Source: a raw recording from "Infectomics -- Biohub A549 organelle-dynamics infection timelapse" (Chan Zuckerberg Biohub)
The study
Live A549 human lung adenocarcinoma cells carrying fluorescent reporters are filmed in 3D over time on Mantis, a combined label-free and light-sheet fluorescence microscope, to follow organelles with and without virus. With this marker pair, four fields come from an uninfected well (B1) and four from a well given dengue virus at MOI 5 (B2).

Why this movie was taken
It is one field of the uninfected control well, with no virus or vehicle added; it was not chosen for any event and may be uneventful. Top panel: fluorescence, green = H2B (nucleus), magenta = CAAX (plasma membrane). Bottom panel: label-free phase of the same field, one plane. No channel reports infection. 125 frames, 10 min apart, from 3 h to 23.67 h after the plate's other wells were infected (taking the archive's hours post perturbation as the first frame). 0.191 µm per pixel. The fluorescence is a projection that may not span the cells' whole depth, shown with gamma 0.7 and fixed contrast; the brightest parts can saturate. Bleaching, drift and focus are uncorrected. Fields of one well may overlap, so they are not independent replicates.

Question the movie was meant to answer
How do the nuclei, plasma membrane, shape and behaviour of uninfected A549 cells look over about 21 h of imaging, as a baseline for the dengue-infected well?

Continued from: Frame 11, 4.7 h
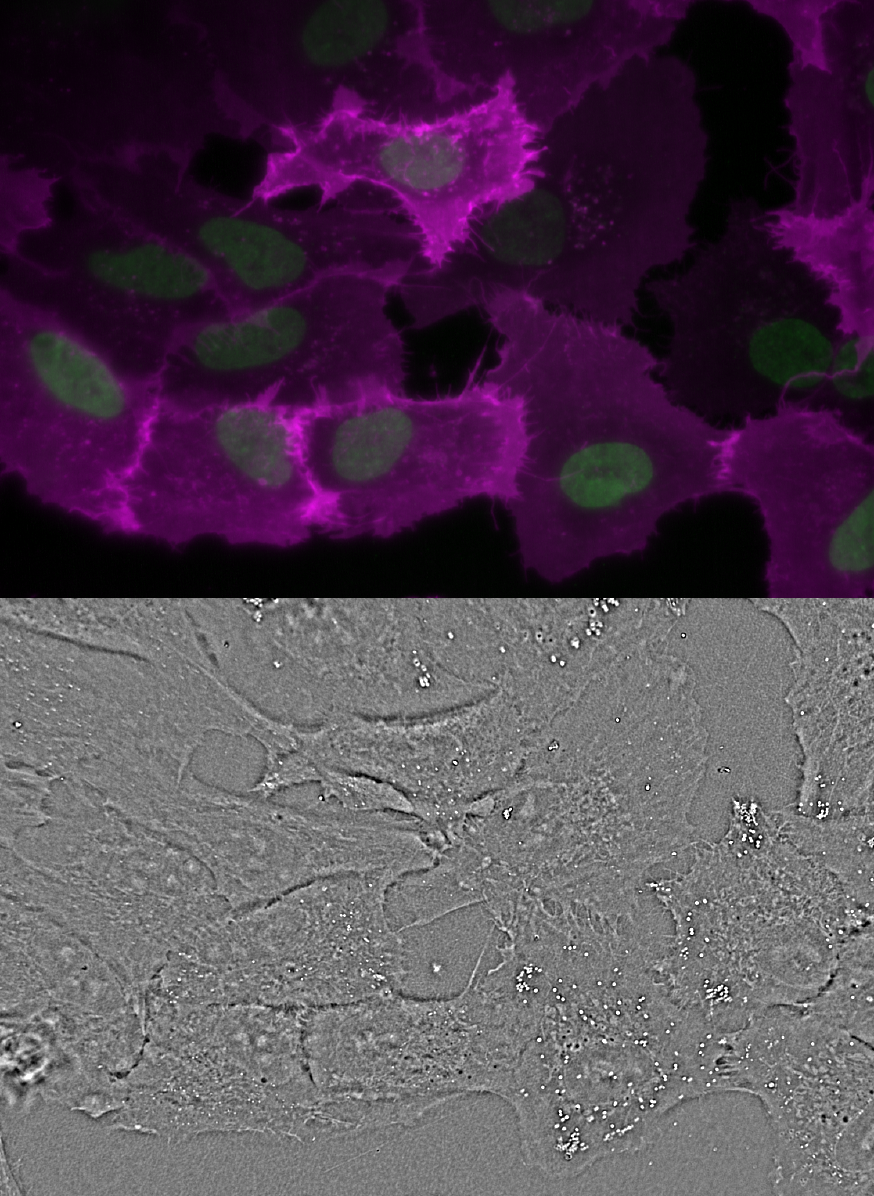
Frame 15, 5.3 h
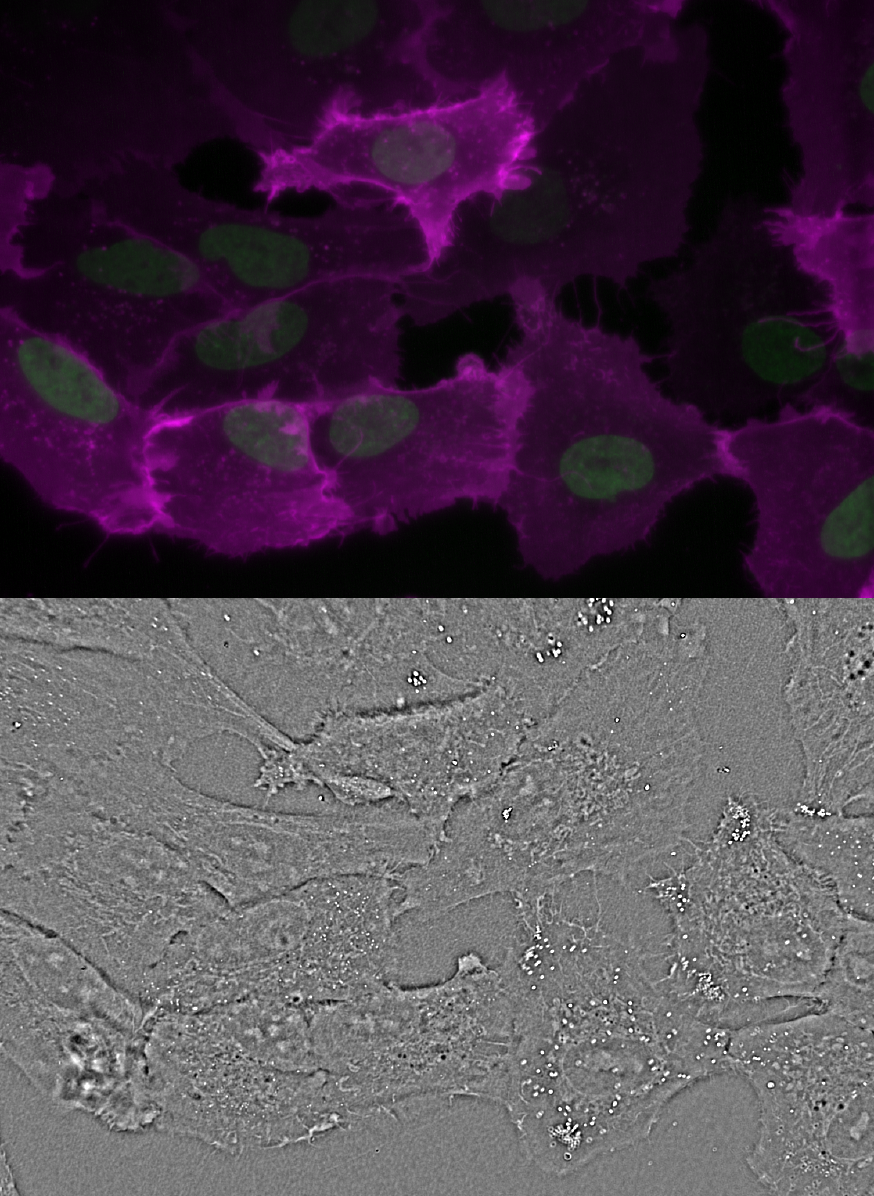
The cell with the strongest H2B signal has lost ground it took from the dim cell. Its upper lamella has narrowed, and the space between the two cells has opened across parallel strands, clearest from 4.8 to 5.0 h in CAAX and phase. These are probably retraction fibres, left where adhesions held while the edge contracted. The dim cell's nucleus has moved a further 2–3 µm, now mainly along the cell's free side, where its margin has also extended.

In the pair, the left-hand cell raised a CAAX-rich flap on its free edge at 4.8 h. It had flattened by 5.2 h as the cell's lower corner pushed against its partner, whose free margin drew back slightly. The left-hand nucleus rotated and moved about 2–3 µm toward the shared border, partly reversing the earlier separation. The right-hand cell curled its gap-facing corner into a compact, phase-visible fold, probably a membrane ruffle. Visible nuclei remain in interphase.

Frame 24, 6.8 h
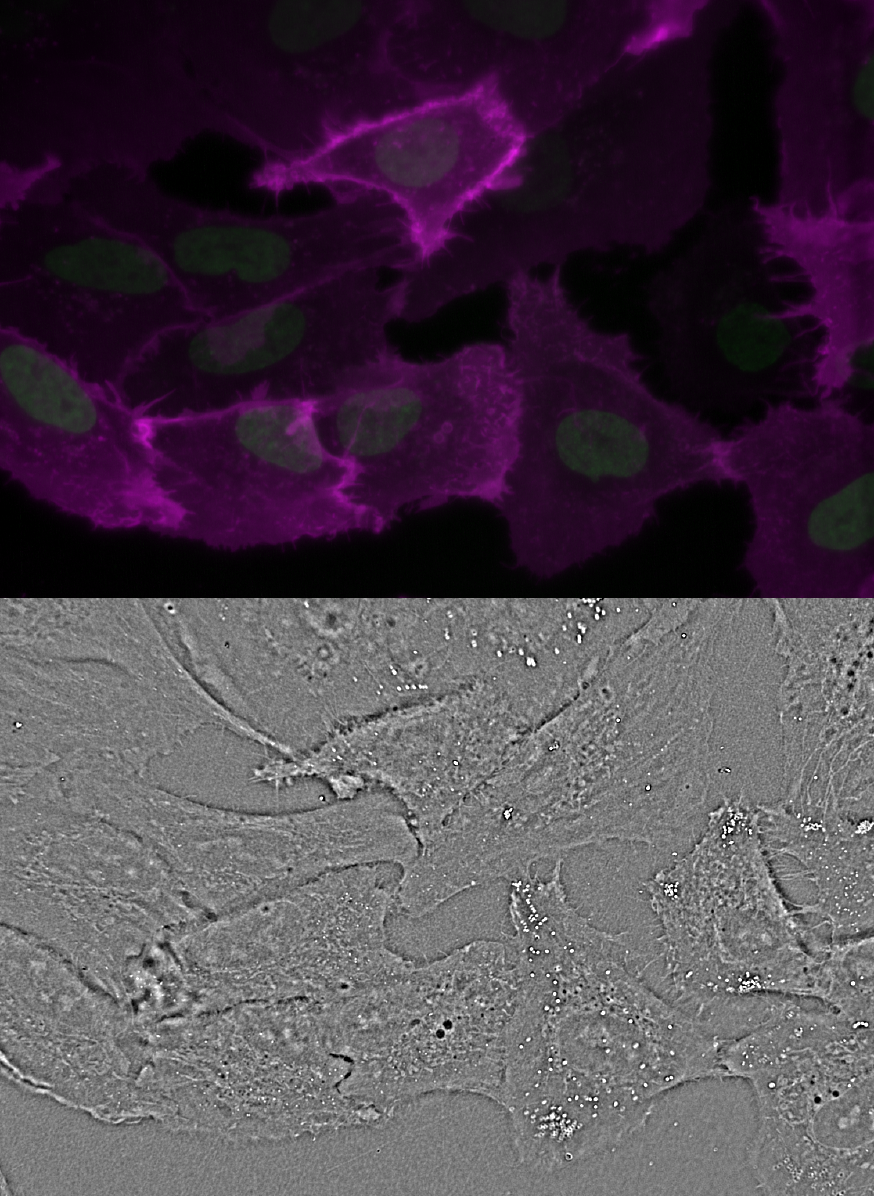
The right-hand cell of the pair has turned its curled corner into a spreading lamella. The fold flattened between 5.3 and 6.0 h, then the margin advanced about 5 µm into the gap in CAAX and phase, so the ruffle's membrane was probably reused for spreading. The same cell drew back its lower free margin, leaving short fibres, as its partner's lower corner pushed farther under the pair.

The dim cell's nucleus moved about 6 µm more toward its front. The strands that spanned the space beside it are gone, but the cell with the strongest H2B signal still reaches its margin with a narrowed upper tip, so the two remain in contact at one point.

Near the right side, a weakly CAAX-labelled cell pulled away from its CAAX-rich neighbour. Its nucleus shifted about 5 µm and looks rounder, while the neighbour's spiky processes span the new gap. Contractile tension probably drove this, since no chromatin condensation accompanies it. H2B has dimmed broadly, more likely bleaching than chromatin change.

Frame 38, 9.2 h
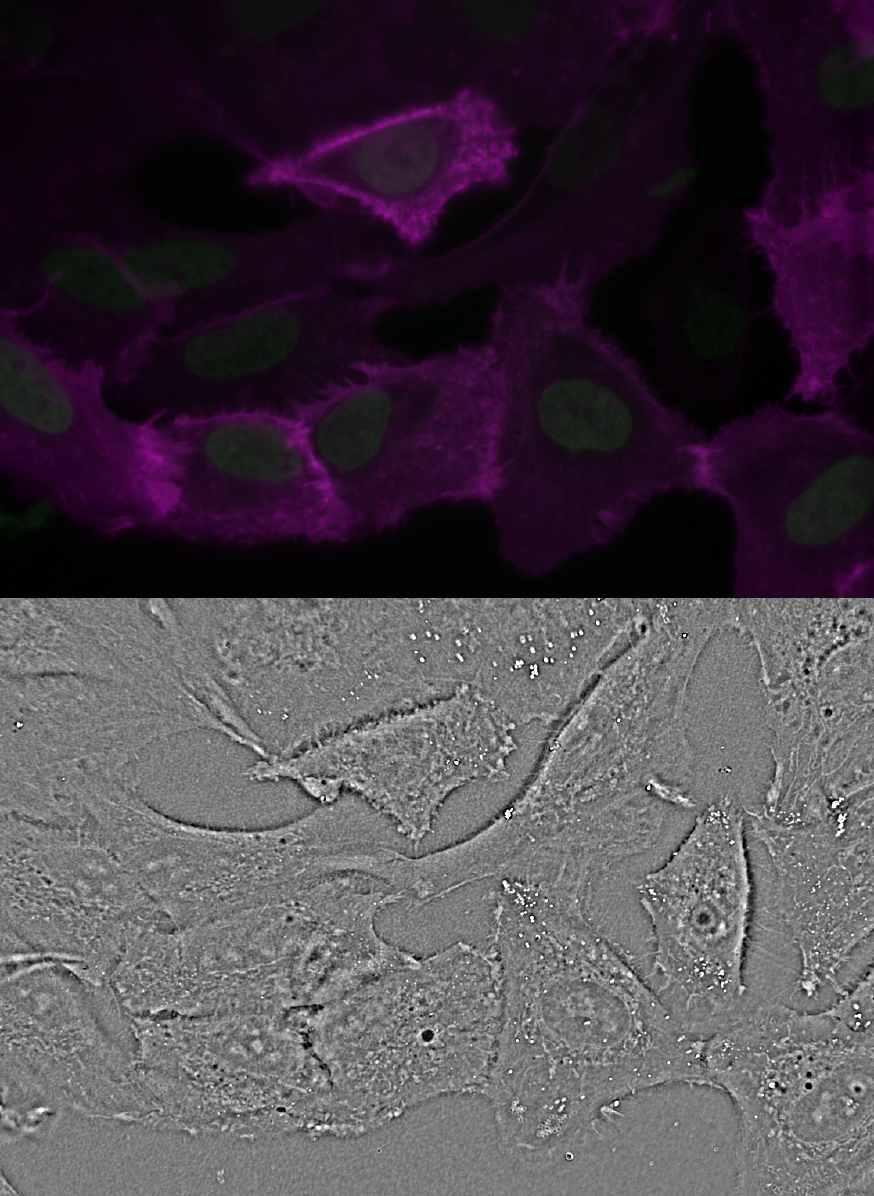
The dim cell, which led the early migration, has broken its contact with the strongly labelled angular cell and drawn its body away. A cleft opens from about 8.3 h and widens to bare substrate by 9.2 h. The retreating edge is smooth, concave and high-contrast in phase, probably a tensed actomyosin bundle strung between remaining adhesions. Its nucleus has moved about 10 µm away from the angular cell since 6.8 h, whereas the angular cell largely held position and its released side became knobbly with membrane folds.

In the pair, the left-hand cell has given up the ground it had pushed under its partner. Their lower border shifted back several micrometres, the membrane fold over its nucleus flattened, and the right-hand nucleus turned more upright.

The weakly labelled cell near the right side narrowed further as its gap widened, consistent with continued contraction. Upper left, one nucleus moved about 8 µm to meet its neighbour and lost its indentation. The clearly visible nuclei remain in interphase; the small, refractile H2B-channel fragment that appeared nearby is probably debris.

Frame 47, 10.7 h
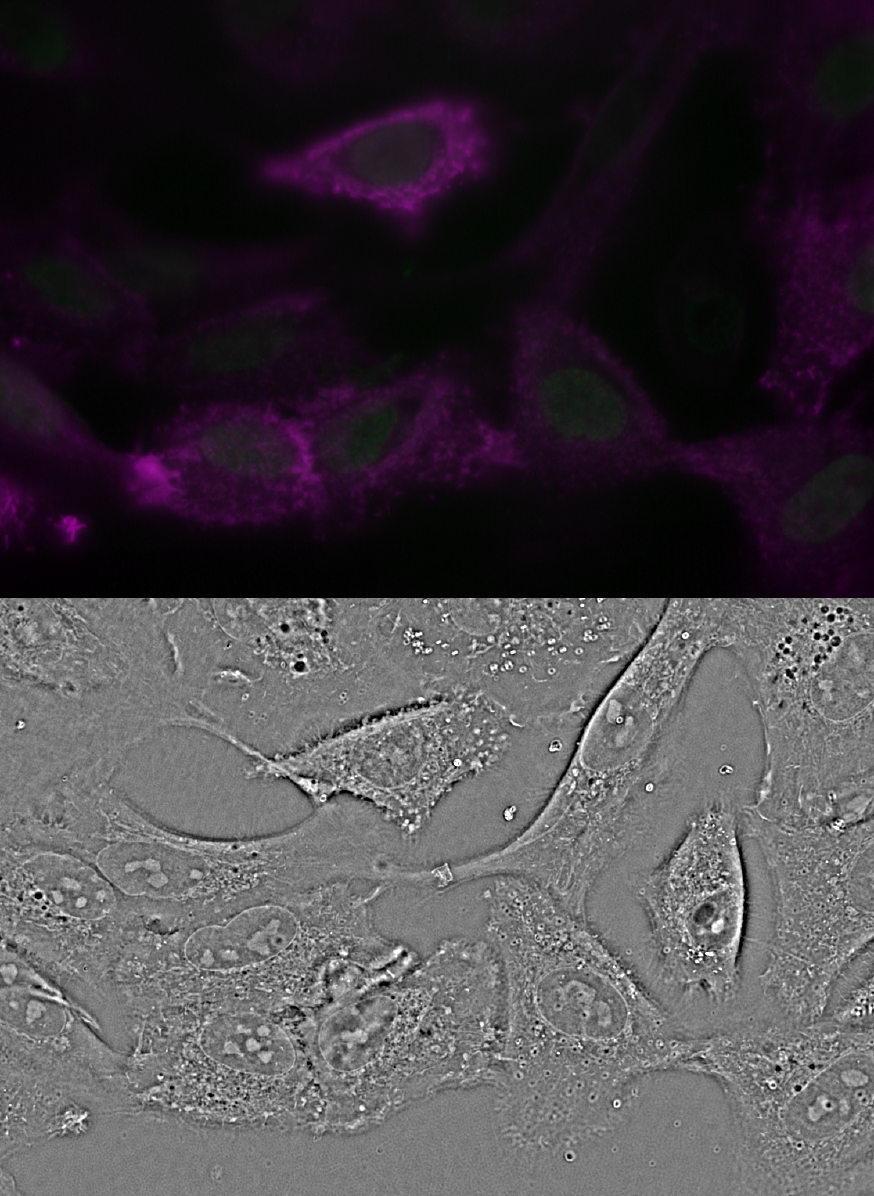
The dim cell, having broken from the angular cell, is now contracting across its width into a spindle. In phase, its margin facing the isolated, weakly labelled cell withdrew, mainly between 9.3 and 10.0 h, leaving bare substrate there, while its tapered tail still reaches the cells to its left. Adhesions are probably holding at the two ends while actomyosin pulls in the unsupported sides. The angular cell hardly moved, so release was one-sided.

In the isolated cell, a round, H2B-free hole some 4–5 µm across has grown at the nucleus, dark in phase beside a bright granule. It is probably a vacuole pressing into or over the nucleus, an early sign of stress.

Upper left, the two touching nuclei shifted together by about 4–5 µm away from the spindle cell, suggesting mechanically coupled neighbours.

Phase now resolves smooth nuclear outlines and several nucleoli per nucleus in the spread cells, supporting interphase. CAAX and H2B have blurred and thin lamellae have faded, but phase shows the lamellae still spread, so a focus shift rather than retraction explains this. The sharper granules likewise do not demonstrate vesicle accumulation.

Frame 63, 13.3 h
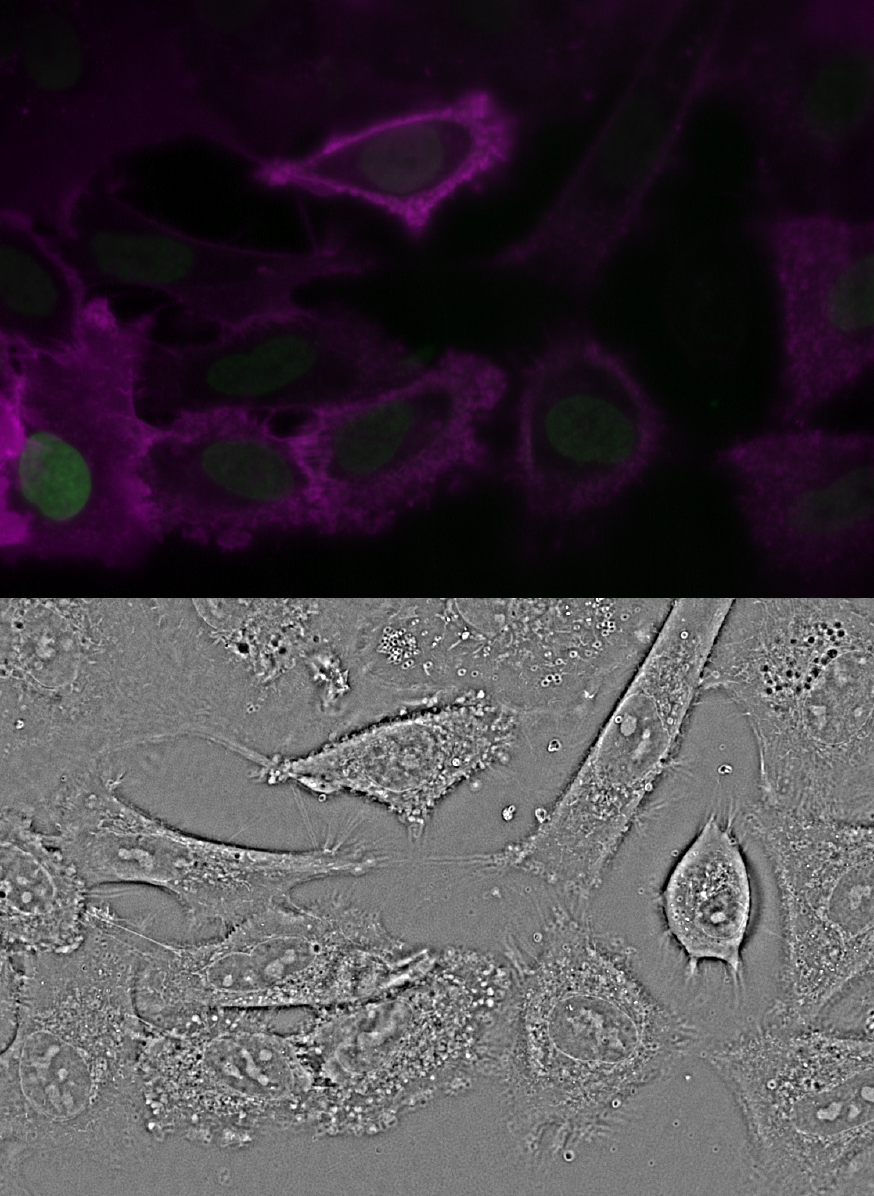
A CAAX-rich cell has crawled into the field from the left, taking the ground below the pair's left neighbour. From about 11.2 h its broad lamella advanced toward the left-hand cell of the pair, and its nucleus followed by roughly 8 µm; by 13.3 h the two margins meet. The former neighbour withdrew out of view, its process thinning to a taut strand before disappearing. The newcomer's H2B outshines resident nuclei, perhaps because it expresses more or had been bleached less.

Elsewhere contacts are breaking. The two upper-left nuclei have separated, the outer cell rounding and pulling away, so the coupling suggested earlier was temporary. The spindle cell's tail withdrew, leaving thin, probable retraction fibres. The cell right of the pair lost its CAAX-rich bridge to its neighbour and became rounder, while the isolated cell shortened into a compact form with fibres at its tips. Actomyosin contraction probably outcompetes adhesion.

Nucleoli remain visible, so this rounding is not mitotic. CAAX edges sharpened again from 12.8 h, supporting the focus-shift explanation.

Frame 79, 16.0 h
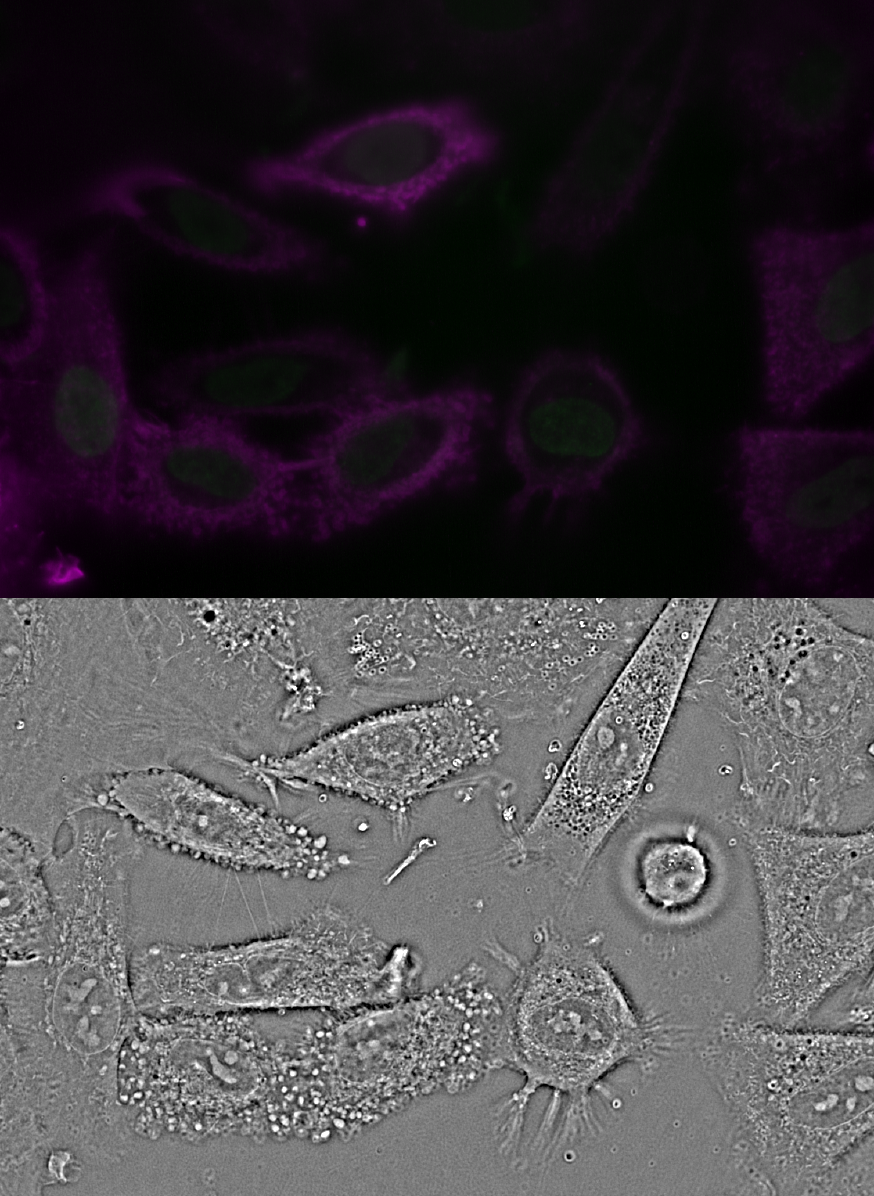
Loss of adhesion now dominates the sheet, and the isolated cell has taken it to the end point. In phase it shortened from a spindle, dropped its lower fibres after 14.7 h and became a refractile sphere about 12 µm across. That is small for a mitotic A549 cell, so detachment or early death is more likely, but its H2B is too faint to rule out division.

The upper-left cell beside the angular cell withdrew its long process and compacted into a beaded-edged spindle. Its nucleus moved about 15 µm toward the angular cell, and thin strands, probably retraction fibres, were left across the widening gap. The cell right of the pair pulled in its skirt, leaving a fan of similar fibres. The dim cell, now the upper-right spindle, began to fill with small, round, phase-dark inclusions from about 15.3 h.

The newcomer instead kept migrating: a lamella led upward at 13.8 h, and its nucleus followed by about 11 µm. A CAAX-rich flap covered that nucleus briefly, probably a neighbour's ruffle. The general CAAX blurring is largely loss of focus; the readable nuclei remain in interphase.

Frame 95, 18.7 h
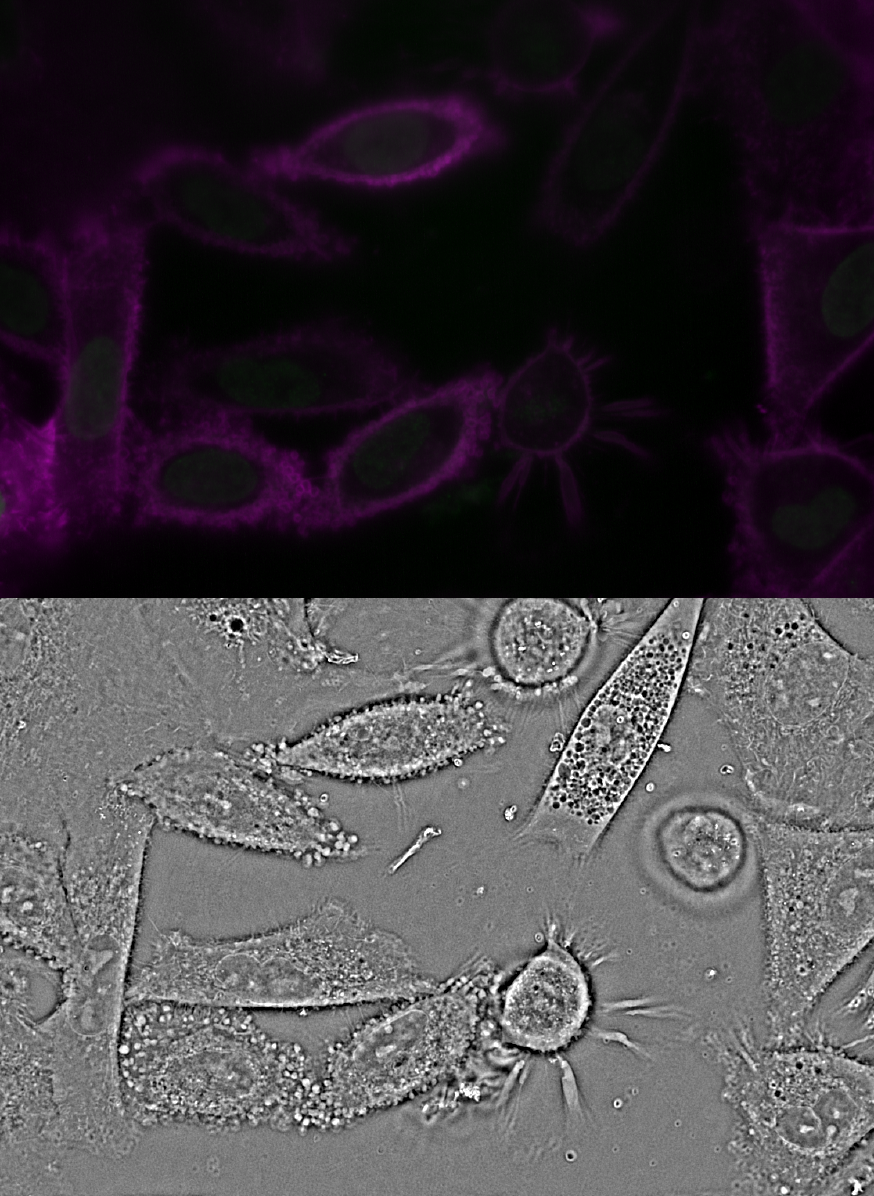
A flat cell at the top has probably entered mitosis without dividing. Its nucleus was smooth at 17.0 h; by 17.3 h its H2B had condensed into a bright, ragged mass as the body pulled in within about 10 min, and it became a fibre-fringed sphere. The mass formed a ring and then a bar by 18.0 h, then turned granular by 18.7 h, with no separation of chromosomes.

The cell right of the pair, rounding since 13.3 h, contracted to about 14 µm across, leaving thick retraction fibres pinned to the substrate. Its nuclear area fell from about 147 µm² at 16.2 h to 61 µm² at 18.5 h, when H2B became clumped. This suggests chromatin condensation, probably in a dying cell, though a nucleus rising out of the sampled depth could add to it.

The isolated sphere enlarged to about 14 µm and became less refractile, without dividing. Detached-cell swelling fits, although defocus could contribute.

The dim cell's inclusions grew and packed its cytoplasm. They are dark in phase where nucleoli are bright, which favours dilute vacuoles, perhaps swollen endolysosomes, over lipid droplets.

The newcomer spread upward to the upper-left cell, its nucleus narrowing beside a straight, CAAX-rich edge, probably squeezed by tensed actomyosin. Culture or imaging stress could underlie the rounding.

